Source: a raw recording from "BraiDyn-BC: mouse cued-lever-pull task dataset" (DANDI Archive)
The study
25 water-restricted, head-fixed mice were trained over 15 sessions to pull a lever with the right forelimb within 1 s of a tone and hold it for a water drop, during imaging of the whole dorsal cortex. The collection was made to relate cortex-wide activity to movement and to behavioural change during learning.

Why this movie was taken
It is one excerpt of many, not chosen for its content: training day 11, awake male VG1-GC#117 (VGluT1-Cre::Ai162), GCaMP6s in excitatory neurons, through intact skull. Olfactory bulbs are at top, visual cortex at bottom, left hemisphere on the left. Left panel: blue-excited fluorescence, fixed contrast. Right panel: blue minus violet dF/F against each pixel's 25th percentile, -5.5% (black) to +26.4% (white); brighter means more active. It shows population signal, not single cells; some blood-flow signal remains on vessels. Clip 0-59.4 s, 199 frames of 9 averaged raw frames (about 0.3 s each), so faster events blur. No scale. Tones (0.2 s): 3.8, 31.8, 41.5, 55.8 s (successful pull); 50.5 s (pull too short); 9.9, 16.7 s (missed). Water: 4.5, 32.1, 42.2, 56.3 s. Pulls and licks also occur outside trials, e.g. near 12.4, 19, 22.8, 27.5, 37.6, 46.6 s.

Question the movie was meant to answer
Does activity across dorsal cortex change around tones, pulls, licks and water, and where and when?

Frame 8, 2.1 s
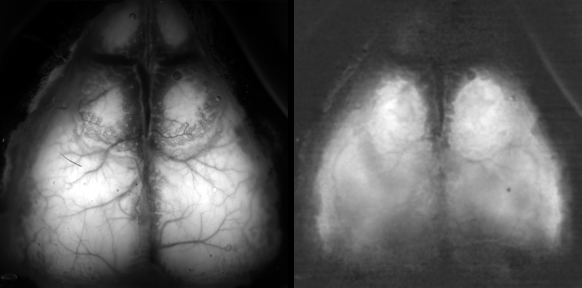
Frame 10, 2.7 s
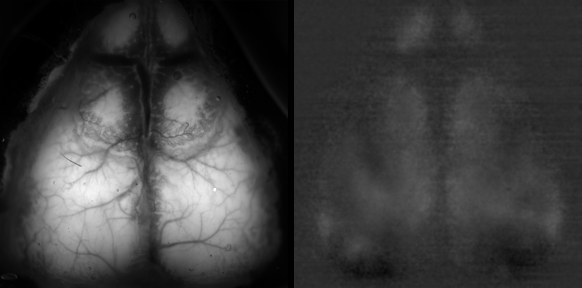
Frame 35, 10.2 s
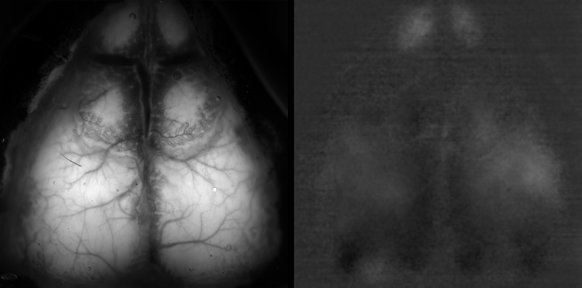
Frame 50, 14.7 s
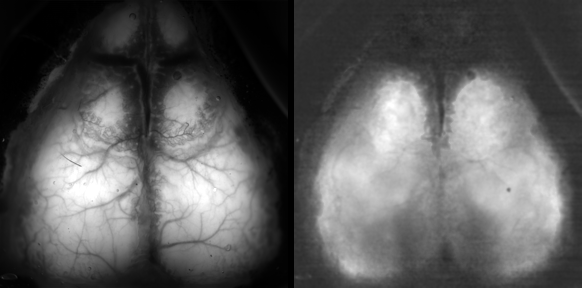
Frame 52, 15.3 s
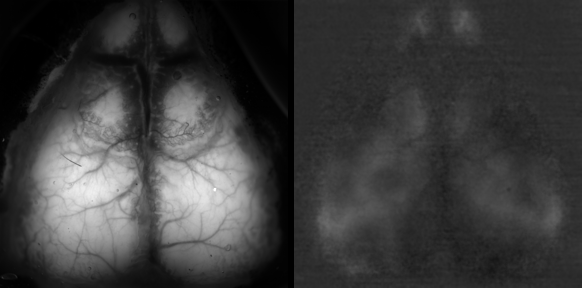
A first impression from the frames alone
A midline sinus flash marks pulls and may separate movement-linked bursts from internally generated ones. Seen: the sinus and its tributaries brighten, with the same hot spot, at 4.8, 32.1, 42.3 and 56.1 s, all within about 0.3 s of the pull, lick or water in the four rewarded trials. The midline stays dark in the bursts at 2.1, 14.7, 16.8 and 18.6 s although cortex is just as bright. It brightens in the frontal-led events at 22.8 s (pull under way) and weakly at 33.9 s (lever deflection). At 46.5 s, exactly at pull onset, it is still dark. The notes treat the flash only as a nuisance. Inference: bracing or abdominal contraction may shift the brain or change venous filling, so the sinus could serve as a built-in body-effort gauge, and its absence supports the movement-free reading of the first bursts.

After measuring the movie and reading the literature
Midline vein brightens briefly when mouse acts
In three of the four mice examined, the big vein along the brain's midline and its branches brightened for a fraction of a second at many lever pulls or licks (11 of 15 pulls in this clip), probably because the veins briefly hold less blood, so this is a blood-vessel signal rather than nerve activity and not a reliable gauge of effort.

What could not be tested comes first. Violet frames, full-rate load, vein diameter and pressure are not supplied, so the cause is inferred. The strong form of the first reader's idea, an effort gauge whose silence means stillness, came out against.

The flash is real. The dark sagittal sinus, its tributaries and one bright junction light up together at 11 of 15 pulls, weakly at 46.5 s and not at 0.1, 24.3 or 56.8 s. Unrewarded pull-and-lick events at 12.6, 37.8 and 51.6 s flash as clearly as rewarded trials, so water is not required. The four frontal bursts at 2.1, 14.7, 16.8 and 18.6 s lack it, as claimed.

It is not a calcium signal. Decoding the display shows raw blue fluorescence at the junction up 38% at 4.5 s; the violet reference, recovered as blue minus corrected, rose about 12% there and 11% on a posterior vein. Dim-pixel damping cannot explain this, since recovered violet is under 1% at the same spot in bursts. The map is the vein tree with one sign, unlike image gradients, and residual shift is at most 0.05 pixel. Both colours brighten when less blood lies in the path. My inference is brief venous emptying or compression, under-corrected by subtraction. Averaging blurs its timing; subtraction gives it its calcium-like look but does not create it.

It repeats in 4 of 5 other clips and 3 of 4 mice. A template built from vessel darkness alone finds it at 33 of 46 bouts in #117, 12 of 13 in #127 and 0 of 5 in #105; #73, which never pulled, flashes with its licks. An earlier, wider mask missed it on #117 day 6, and lick versus pull as trigger is unresolved.

As a gauge it is poor. Flash and load correlate over all bins in this clip (rho 0.53), but not among pulls in any of four clips, and 13 of 41 high-load bins lack it. All 13 large frontal peaks with a flash were in or just after a pull bout, yet at least 7 of 21 without one also fell on pulls. Quietness of the 2.1, 14.7 and 16.8 s bursts rests better on load (0.1-0.3).

The source paper does not discuss it in the passages read. The nearest opened paper, Eyre et al. (PMC11931294), reports a fast haemoglobin fall in large veins near the sagittal sinus at running onset, also independent of movement size; Gao and Drew report dural constriction in running. What is left as new is discrete pulls and licks, brevity, and false activity after correction.

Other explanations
1. Lateral brain shift left by rigid registration. Predicts paired bright/dark vessel edges; veins instead fill with one sign, shifts up to 0.05 px, gradient correlations near 0. About 5% as sole cause.
2. Axial displacement or flattening of brain against skull, thinning or defocusing veins without changing venous blood. Not testable in these one-photon images. About 15%.
3. Neural activity beside the midline. Flash has the vein branching pattern, brightens violet and is absent in equally bright bursts. Under 3%.
4. Reward or water. Not required: 7 of 7 unrewarded lick-and-pull events flash at violet z 4.2 or more, and #73 flashes with no water.
5. Lick rather than pull as trigger. Open. In the main clip the 3 lickless pulls give spot z <0, about 0 and 6.3 (0.1, 24.3, 33.8 s); #73 flashes with licks and no pull; #127 flashes at its 51.1 s licks before the pull. Against: day 6 has a lickless pull with z 5.3, and #105 licks for about 20 s without a clear flash.
6. Processing, averaging or excerpting. Averaging can blur but not create a vessel-shaped flash; subtraction does create its calcium-like appearance, but the raw blue channel has it. The clip was not chosen for content and it recurs in 4 of 5 others. Non-event maximum violet z 2.6-4.2, so z>4 is a marginal cut-off in #127.

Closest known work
NEAREST: PMC11931294 (Eyre et al. 2025, opened). Same: head-fixed awake mice, wide-field imaging, large veins draining into the sagittal sinus, and meningeal veins, show a fast fall in total haemoglobin at movement onset whose size does not depend on movement size; proposed as space-saving. Different: running rather than pull or lick; haemoglobin spectroscopy over a smaller window. Left as new: discrete pulls and licks, under about 1 s, and appearance as false calcium after violet subtraction.

PMC4181491 (Gao & Drew abstract, opened): most dural vessels constrict during running (-11%), some do not respond. Full paper PMC4764666 could not be opened.

Garborg et al. 2025 preprint (abdomen-brain mechanical coupling): seen only as a citation in PMC11931294; a lead only.

PMC12119086 (haemodynamic occlusion in GFP mice; not opened, abstract): says occlusion contamination is well recognised in widefield calcium imaging.

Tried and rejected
- A wide sinus mask with median filtering found pull-locking in the main clip, day 1 and #127, but not in #117 day 6 (0.32 versus null 0.38) or #105. It was diluted by cortical spread; replaced by an anatomical vessel-darkness template with cortical activity regressed out. The change of method was made after seeing this failure.
- The corrected-channel template is weaker than violet: z>4 in 9/14, 10/17, 1/15, 12/13, 0/5.
- Lateral motion: rejected. Reward as requirement: rejected.
- Effort gauge: across all 2 s bins load and flash correlate (rho 0.53, p=0.002, main clip spot), which favours the first reader, but it mostly reflects whether there was a pull; 0.49, p=0.09 among pull bins and 0.33, p=0.24 per pull. #105 also has load rho 0.60 (corrected) and 0.38 (violet) without pull-locked flashes. Flash tends to follow pull duration in #117 (rho 0.47, p=0.09; 0.48, p=0.05).
- Classifier: 34 large frontal peaks; all 13 with violet z>4 lie in or just after a pull bout; of 21 below, at least 7 fall on pulls (33.9 s main; 28.8 s day 6; 24.3, 27.6, 31.8 s day 1; 18.9, 57.9 s #105).
- Vessel-patterned signal is not wholly absent in bursts: burst violet map versus vessel darkness r=0.32, amplitude near zero.
- Limits: 8-bit gamma-coded frames, 0.3 s bins, load as 2 s means, derived violet approximate. Two final searches refused for quota.

